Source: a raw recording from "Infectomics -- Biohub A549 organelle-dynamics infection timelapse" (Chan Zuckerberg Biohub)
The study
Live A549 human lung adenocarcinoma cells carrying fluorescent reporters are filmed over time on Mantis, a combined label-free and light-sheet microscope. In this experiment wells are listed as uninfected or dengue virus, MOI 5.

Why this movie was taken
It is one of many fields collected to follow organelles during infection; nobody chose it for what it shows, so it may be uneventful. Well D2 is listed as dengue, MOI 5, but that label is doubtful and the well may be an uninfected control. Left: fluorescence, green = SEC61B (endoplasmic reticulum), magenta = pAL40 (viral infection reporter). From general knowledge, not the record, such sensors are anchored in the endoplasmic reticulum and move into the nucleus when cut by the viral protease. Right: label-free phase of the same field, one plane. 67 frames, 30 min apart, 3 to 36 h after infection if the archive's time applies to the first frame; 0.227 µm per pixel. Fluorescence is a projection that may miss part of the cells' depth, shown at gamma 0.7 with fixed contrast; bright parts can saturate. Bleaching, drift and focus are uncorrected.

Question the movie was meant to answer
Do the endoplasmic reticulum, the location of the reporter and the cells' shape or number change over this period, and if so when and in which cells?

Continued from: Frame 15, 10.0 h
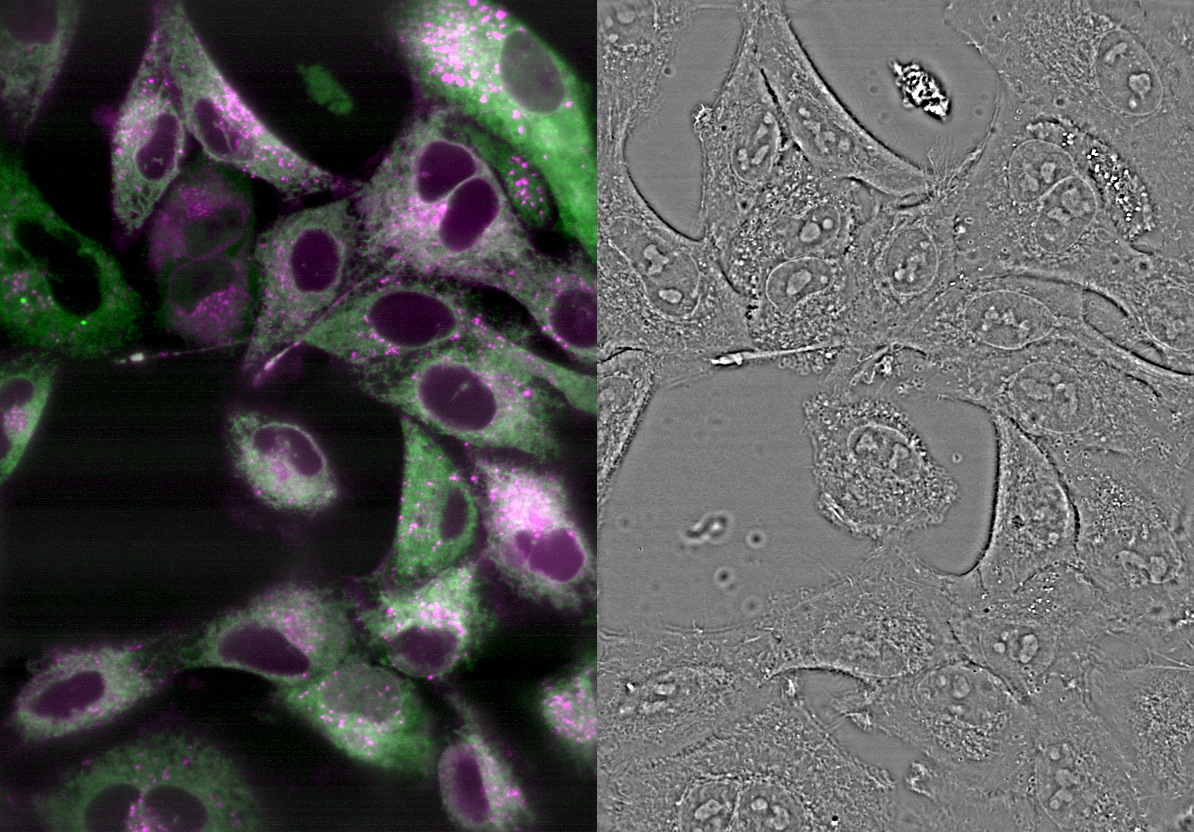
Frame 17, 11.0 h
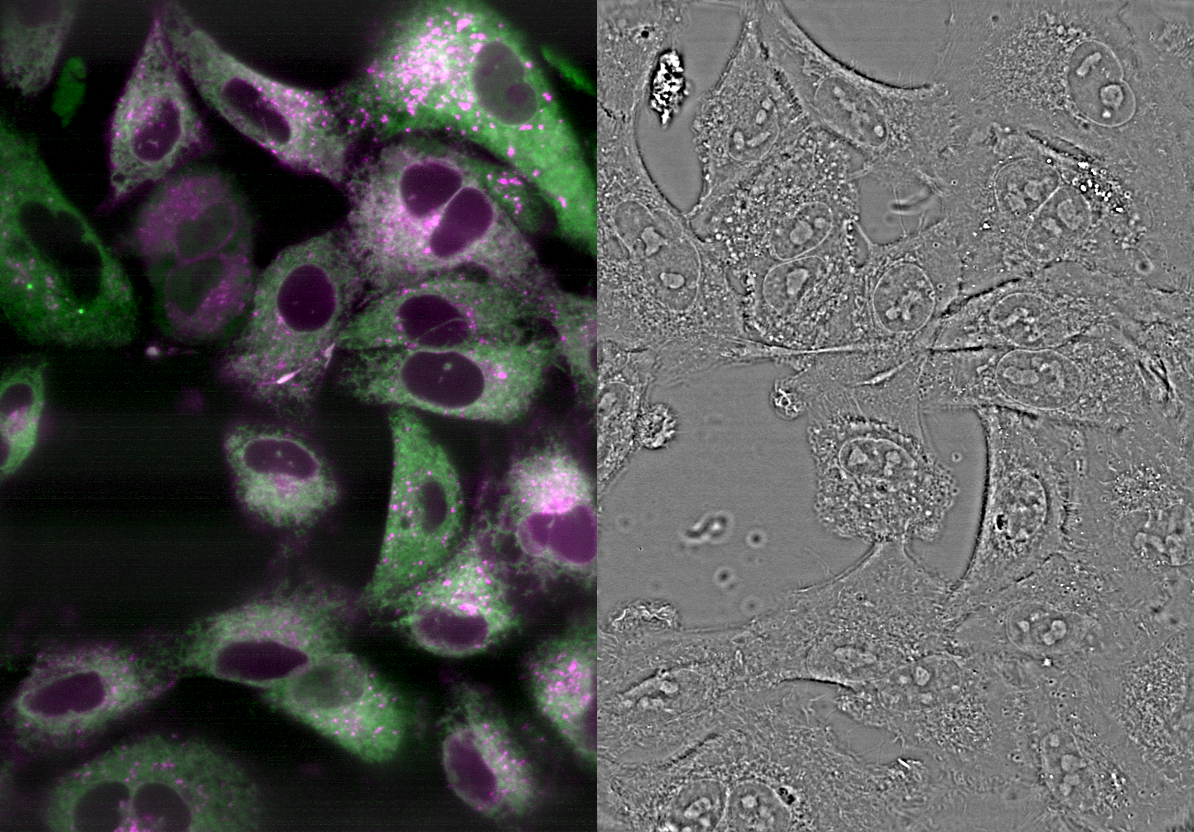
The two SEC61B-marked cells of the central group settle after the recoil at 10 h. They draw in their long processes, and by 11 h they lie compactly with their nuclei nearly touching. The upper nucleus narrows and gains a SEC61B-lined crease. Nuclear envelope area probably became excess as pulling eased, which supports the fold reading, though neighbour pressure could also crease it. The upper cell of the former central pair spreads into the vacated space, its ER lace reaching past the bright stranded stub.

The large SEC61B-rich cell near the recent daughters extends a punctate, pAL40-rich margin across open substrate until it apparently meets one daughter. The triangular cell lengthens toward its neighbour below.

The pAL40-rich cell's nucleus remains brightest but does not clearly rise relative to its cytoplasm, so cleavage is still unsupported. Refractile clumps appear at cell edges, probably drifting debris; no resident cell visibly divides or dies.

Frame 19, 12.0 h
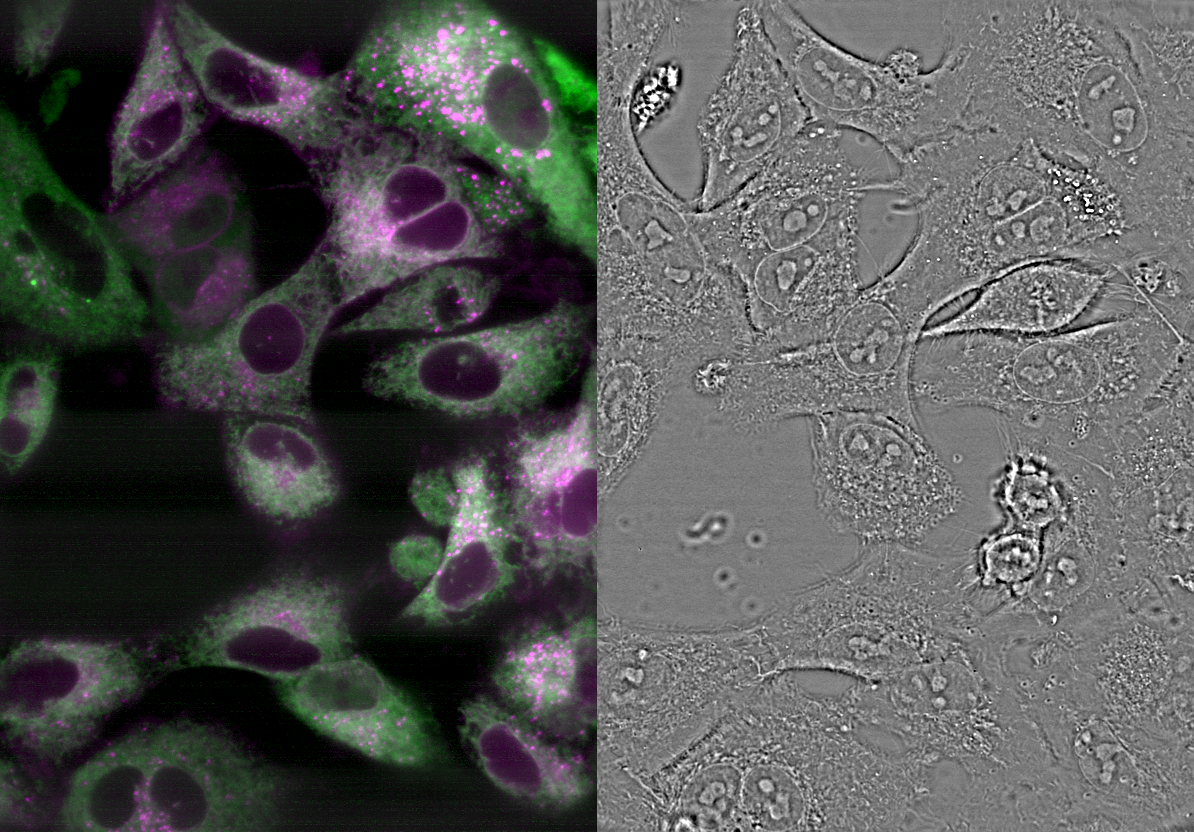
The SEC61B-rich triangular cell most likely divides. At 11.5 h it is shrinking inward but still has a dark nuclear area; by 12 h two similar-sized, rounded, phase-bright bodies sit side by side in its place, both filled with SEC61B. ER shared about equally fits cytokinesis, with the ER partitioned between daughters. Fragmentation in cell death could also leave rounded, rough-edged pieces, so respreading should decide. The neighbour below draws its ER into a process alongside them.

The upper of the two compact central cells loses its nuclear crease by 11.5 h, as expected for a reversible fold. By 12 h it pulls into a thick spindle; its nuclear rim becomes indistinct and the ER-free area turns small and ragged, ringed by pAL40 puncta. It may be entering mitosis, or ER may simply be overlapping the nucleus as the cell thickens.

The upper cell of the former central pair spreads down to the lone cell. No nucleus shows a convincing pAL40 rise, so cleavage remains unsupported.

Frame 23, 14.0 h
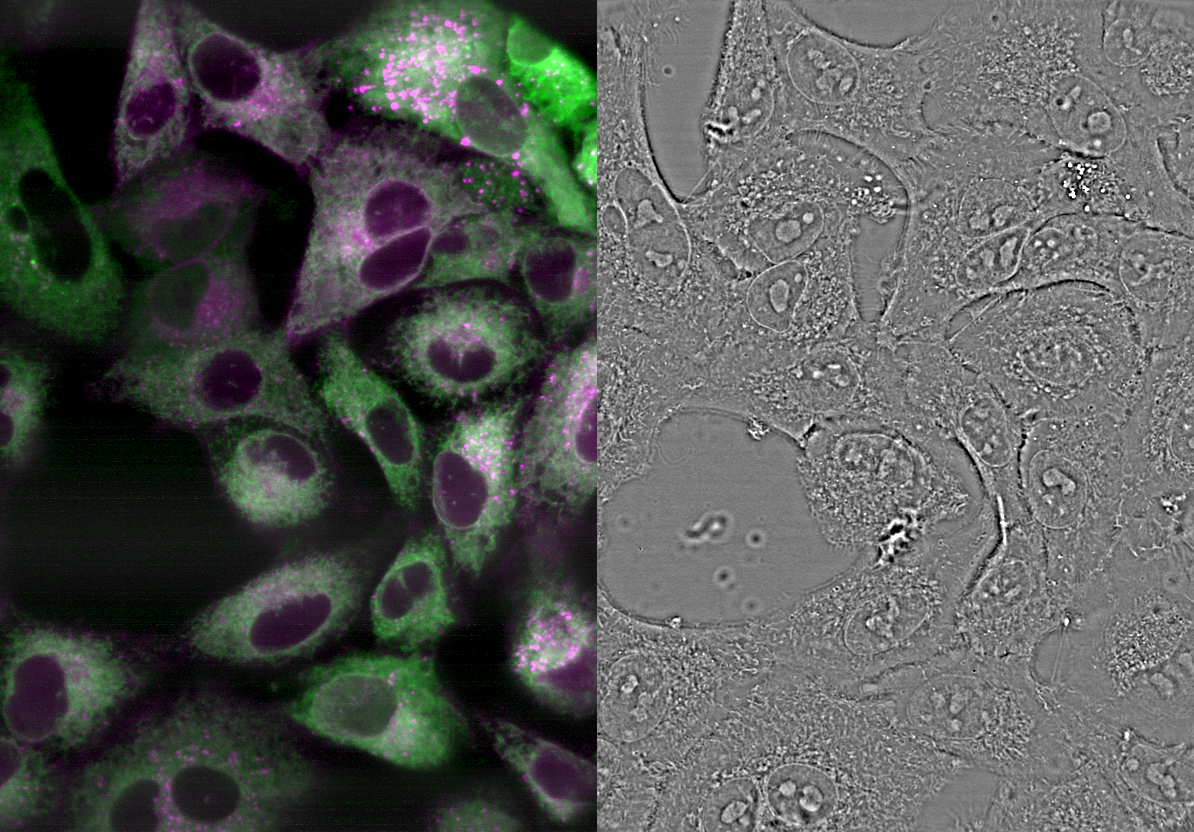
Two divisions finish, adding two cells to the field. The SEC61B-rich bodies seen at 12 h respread and hold rimmed nuclei by 12.5 h, which confirms division over fragmentation. The compact spindle was entering mitosis too: it is two bodies at 12.5 h, and its daughters flatten beneath the binucleate cell by 14 h.

The first pair's nuclei re-form creased by SEC61B-marked membrane. The upper one smooths by 13.5 h, while the lower stays split by an ER-lined cleft, perhaps a deep fold left by envelope reassembly around the chromosomes.

The spindle's neighbour below, the other of the two compact central cells, rounds its outline as its oval nucleus becomes notched, with ER and pAL40 puncta in the notch. Centrosomal pressure or early mitosis could explain this; neither is shown. The binucleate cell disperses its dense juxtanuclear ER as it spreads, and the reporter-rich pair's nuclei move apart. No nucleus, including those of the new daughters, gains convincing pAL40, so cleavage remains unsupported.

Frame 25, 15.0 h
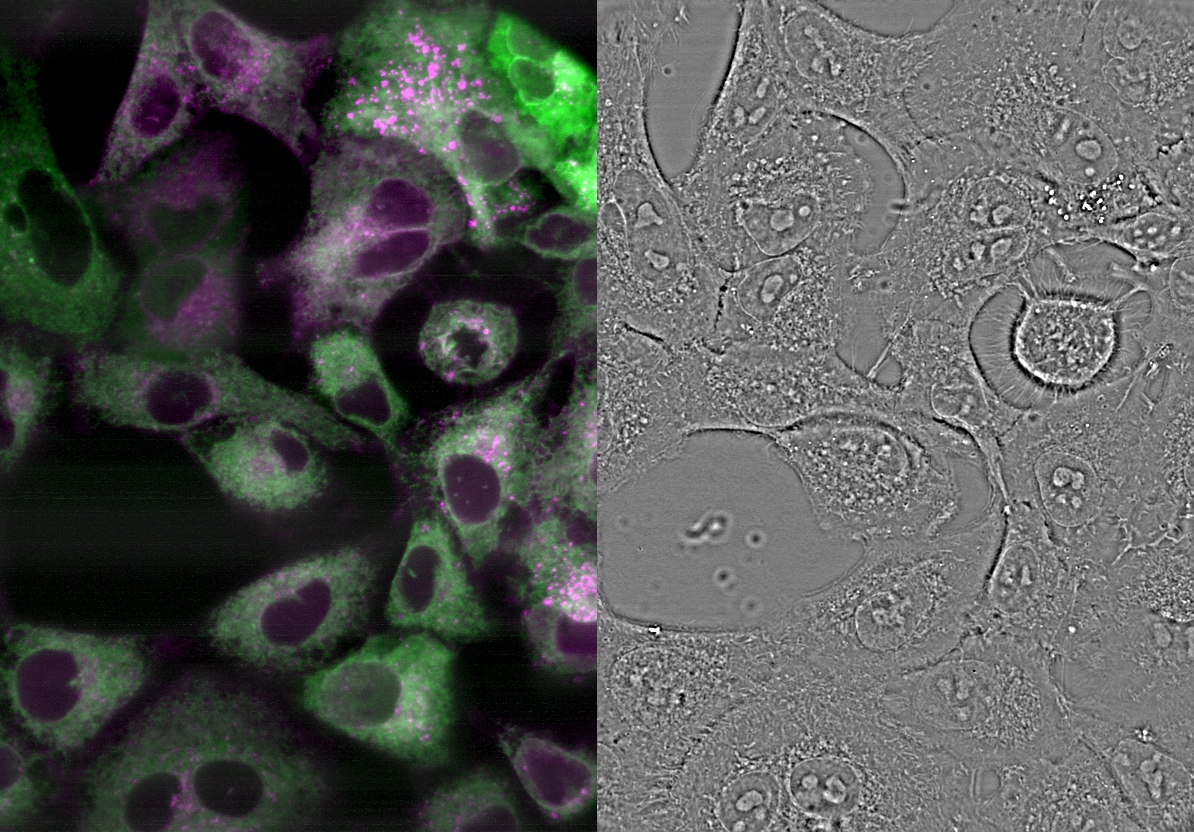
The cell with the notched nucleus enters mitosis, the third cell to divide or begin dividing within about four hours. It is still spread at 14.5 h, with ER and pAL40 puncta filling the notch. By 15 h it has rounded into a compact, phase-bright body held by radial retraction fibres. SEC61B forms a ring around a small, ragged ER-free area, probably the condensed chromosomes, with pAL40 puncta also outside it. This strengthens the early-mitosis reading of the notch; centrosomes often press into the nucleus before its envelope breaks down.

The lower SEC61B-rich daughter largely loses its nuclear cleft, so that was a fold that smoothed out. The binucleate cell withdraws its pointed tail, and one daughter beneath it narrows as it crawls away. No nucleus shows a convincing selective rise in pAL40, so cleavage remains unsupported, and cells continue to cycle.

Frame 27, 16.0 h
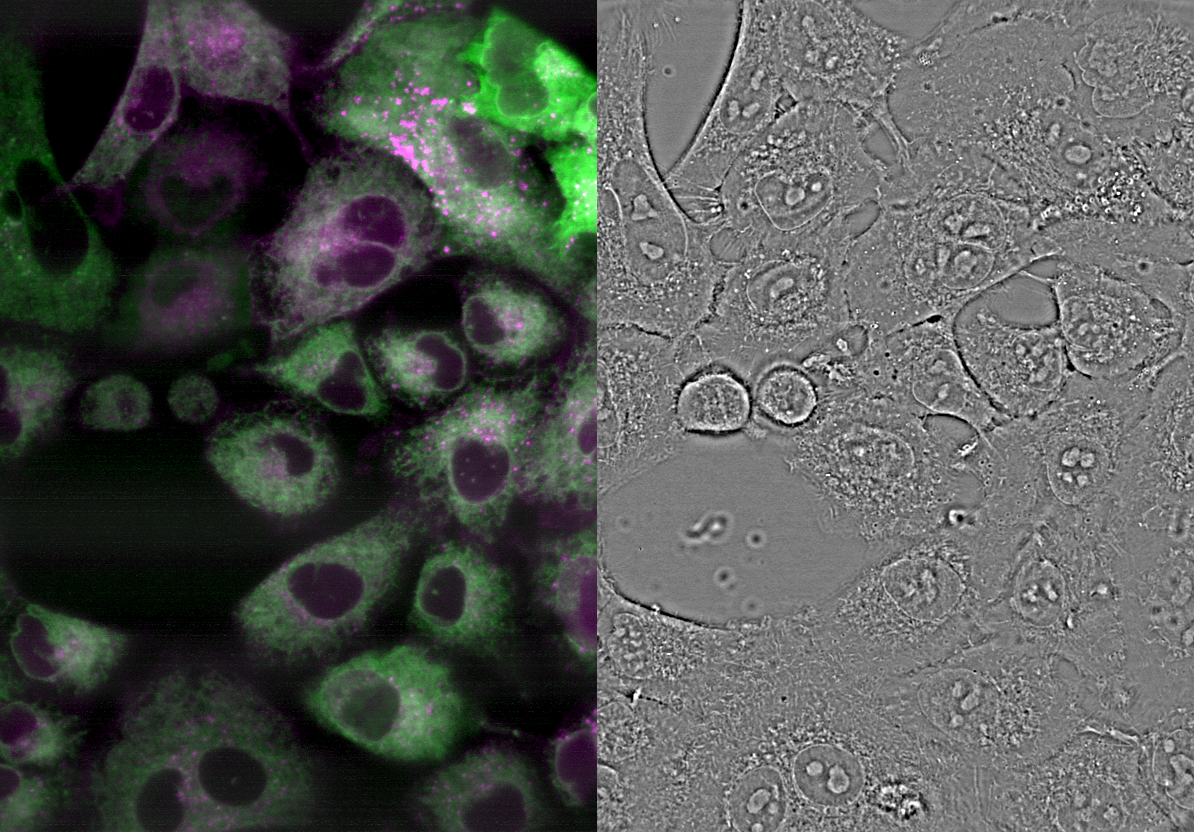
Mitosis continues in a cluster, so these cells are still cycling. The cell that had rounded by 15 h becomes two bodies by 15.5 h, which confirms mitosis, and by 16 h its daughters are flattening. SEC61B rims their kidney-shaped nuclei, with ER and pAL40 puncta in each hollow. Nuclei often re-form curved around the centrosome region after division, which could explain the shape.

The long cell to their left, with the oval nucleus, was spread at 15 h. It rounds up by 15.5 h and is two phase-bright bodies by 16 h. Both hold SEC61B, so cytokinesis is likelier than fragmentation, although nearby blebs make respreading the test. The notched-nucleus cell at the lower left edge rounds, then is replaced by two smaller cells, probably daughters; the field edge limits certainty.

In one daughter of the 7 h division, above the reporter-rich pair, pAL40 brightens over the nucleus still visible in phase. SEC61B veils it too, so overlying ER or puncta could explain this; it deserves following, but cleavage is not shown. In the reporter-rich pair itself, the upper cell's nucleus stays dark with a reporter-marked rim. The new daughters' nuclei stay pAL40-low.

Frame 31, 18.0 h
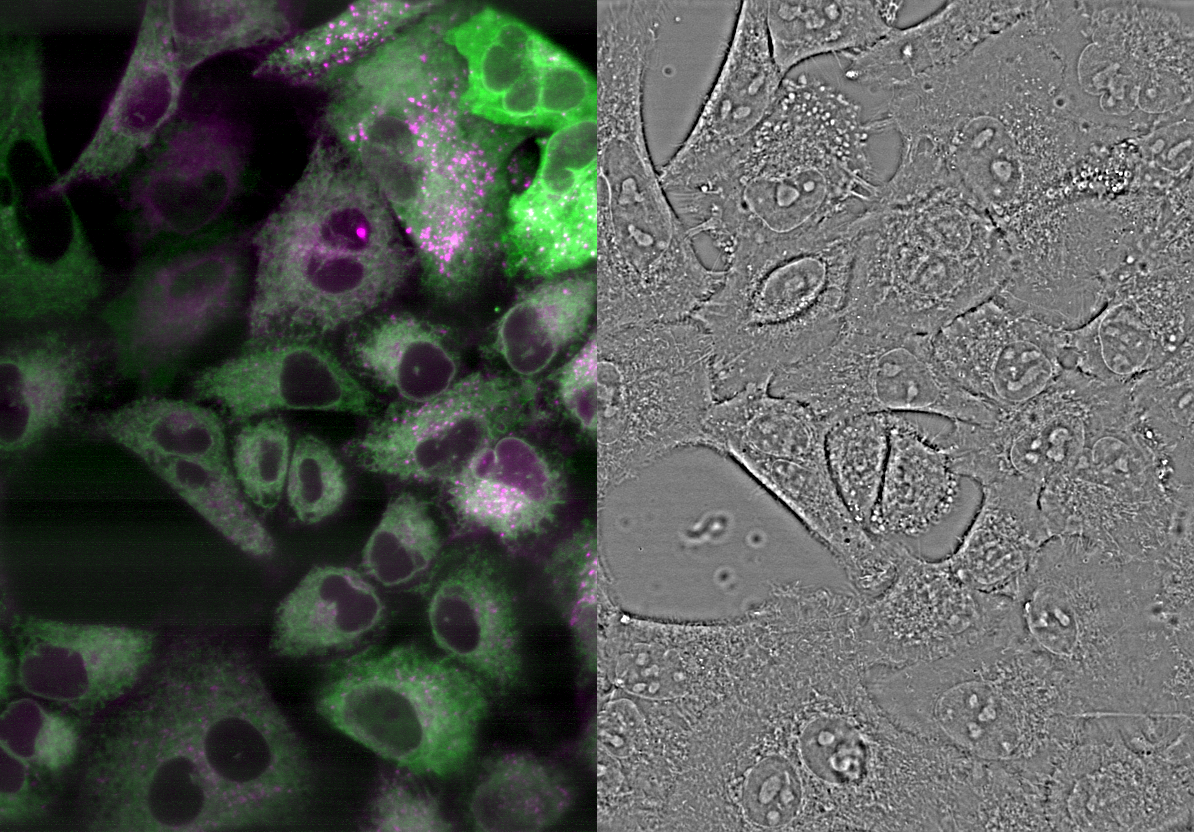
The cells keep cycling, and at least two more divide within two hours. The notched-nucleus cell beside the gap is veiled by ER with two dark nuclear areas at 17 h, rounds up by 17.5 h and is two daughters by 18 h. The cell below it is spread at 17 h, then follows the same course. SEC61B rims all four daughter nuclei, as expected once the envelope re-forms. The two rounded bodies of 16 h respread with rimmed nuclei, confirming division. The earlier daughters' kidney-shaped nuclei fill out, so their hollows were largely transient.

In the binucleate cell, SEC61B lines cross the upper nucleus, probably envelope folds, while a pAL40 spot at its margin grows from 16.5 to 18 h. A single spot suggests an aggregate or vesicle; freed reporter should spread through the nucleus.

Near the right margin, a cell emerging after probable division has a lobed nucleus with more pAL40 than its neighbours' by 17.5 h. High expression or cytosol trapped at mitosis could explain this, so cleavage remains unproven.

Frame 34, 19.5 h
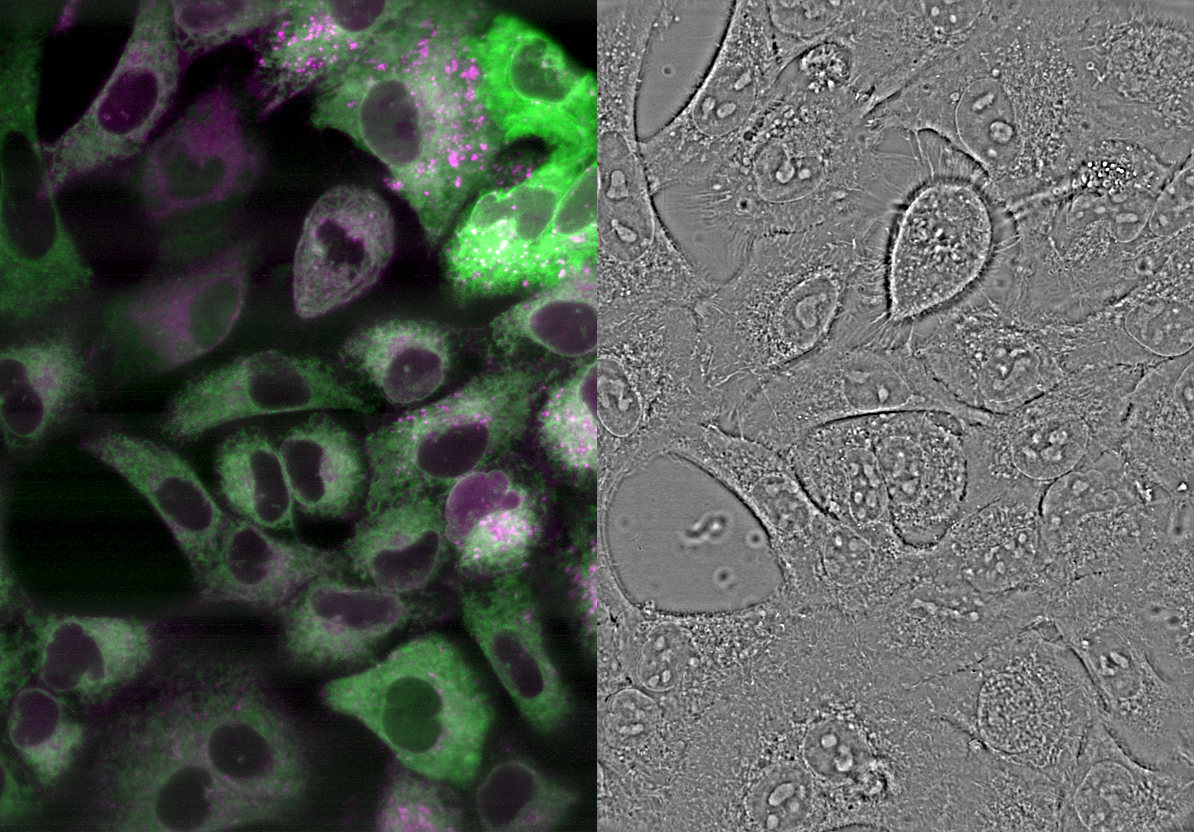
The binucleate cell enters mitosis with both nuclei together. Its two rimmed nuclei persist to 19 h; by 19.5 h it has rounded into a teardrop, tethered by retraction fibres, and SEC61B marks curved, layered ER around one ragged ER-free area. Both nuclear envelopes have probably broken down within 30 min, letting both chromosome sets gather on a shared spindle, with the ER excluded from it. Its earlier nuclear-edge pAL40 spot shrinks, splits or moves by 18.5 h and is no longer distinct at 19.5 h, which fits an aggregate or vesicle better than freed reporter.

The latest daughters spread; in one pair the nuclei enlarge and the gap between the cells closes. In the SEC61B-rich cell below, the nucleus becomes notched, and phase shows granules where nucleoli were clear, possibly early mitosis or overlying ER.

The cell near the right margin keeps its multilobed, pAL40-rich nucleus, possibly from faulty chromosome segregation. Its level does not clearly rise, so cleavage remains unsupported.

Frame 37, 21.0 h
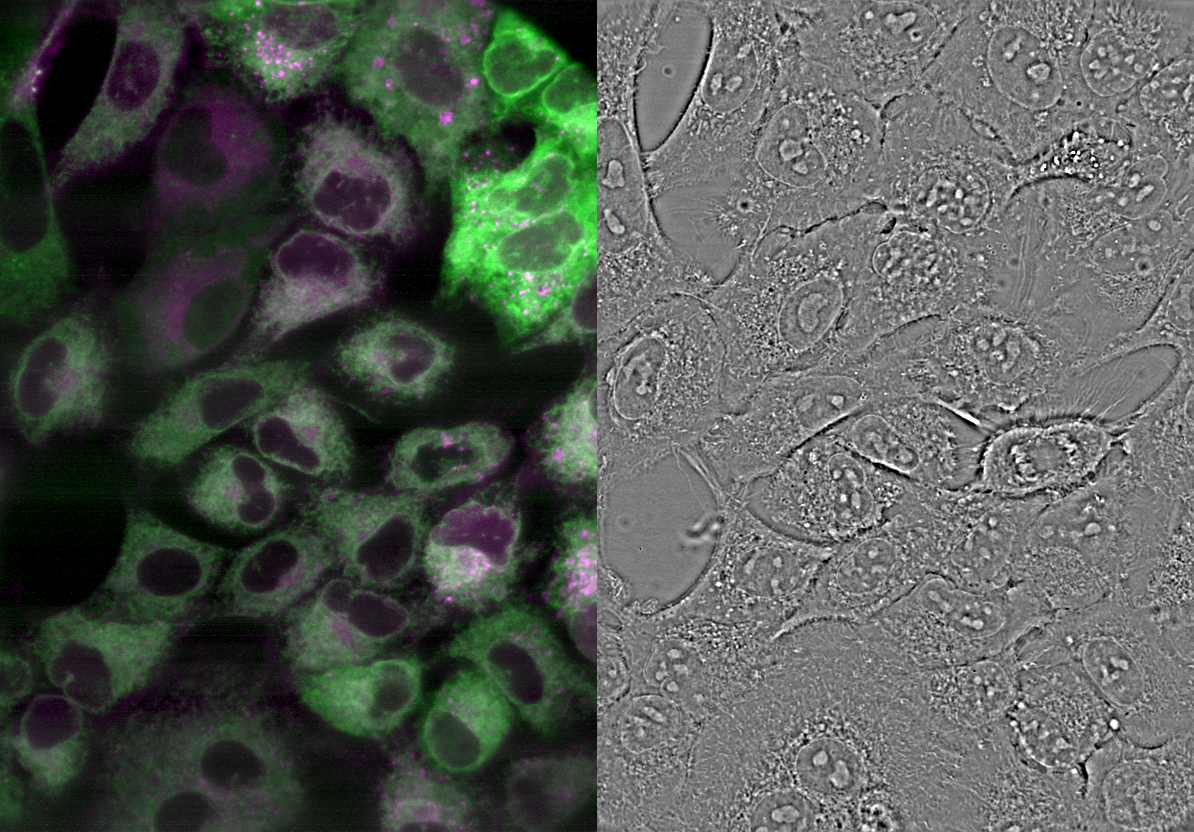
Division resolves the binucleate state: the teardrop-shaped mitotic cell becomes a compact, lobed body at 20 h and two daughters by 20.5 h, each with one SEC61B-rimmed nucleus. This supports both chromosome sets sharing one spindle; the daughters probably inherit extra chromosomes. The upper nucleus keeps creases of SEC61B-marked membrane, likely folds or ER trapped as the envelope re-formed.

Two more SEC61B-rich cells round by 20 h and have divided by 20.5 h: the one with the notched nucleus, confirming early mitosis at 19.5 h, and one at the upper right edge.

The cell above the multilobed nucleus is next. A bright pAL40 spot lies over its nucleus at 20 and 20.5 h; by 21 h the cell has rounded, and SEC61B encloses a ragged ER-free area, probably chromosomes and spindle. Such a spot fits a vesicle or aggregate better than freed reporter. The multilobed nucleus stays pAL40-rich without a clear rise. Cleavage remains unsupported, and no cell visibly dies.

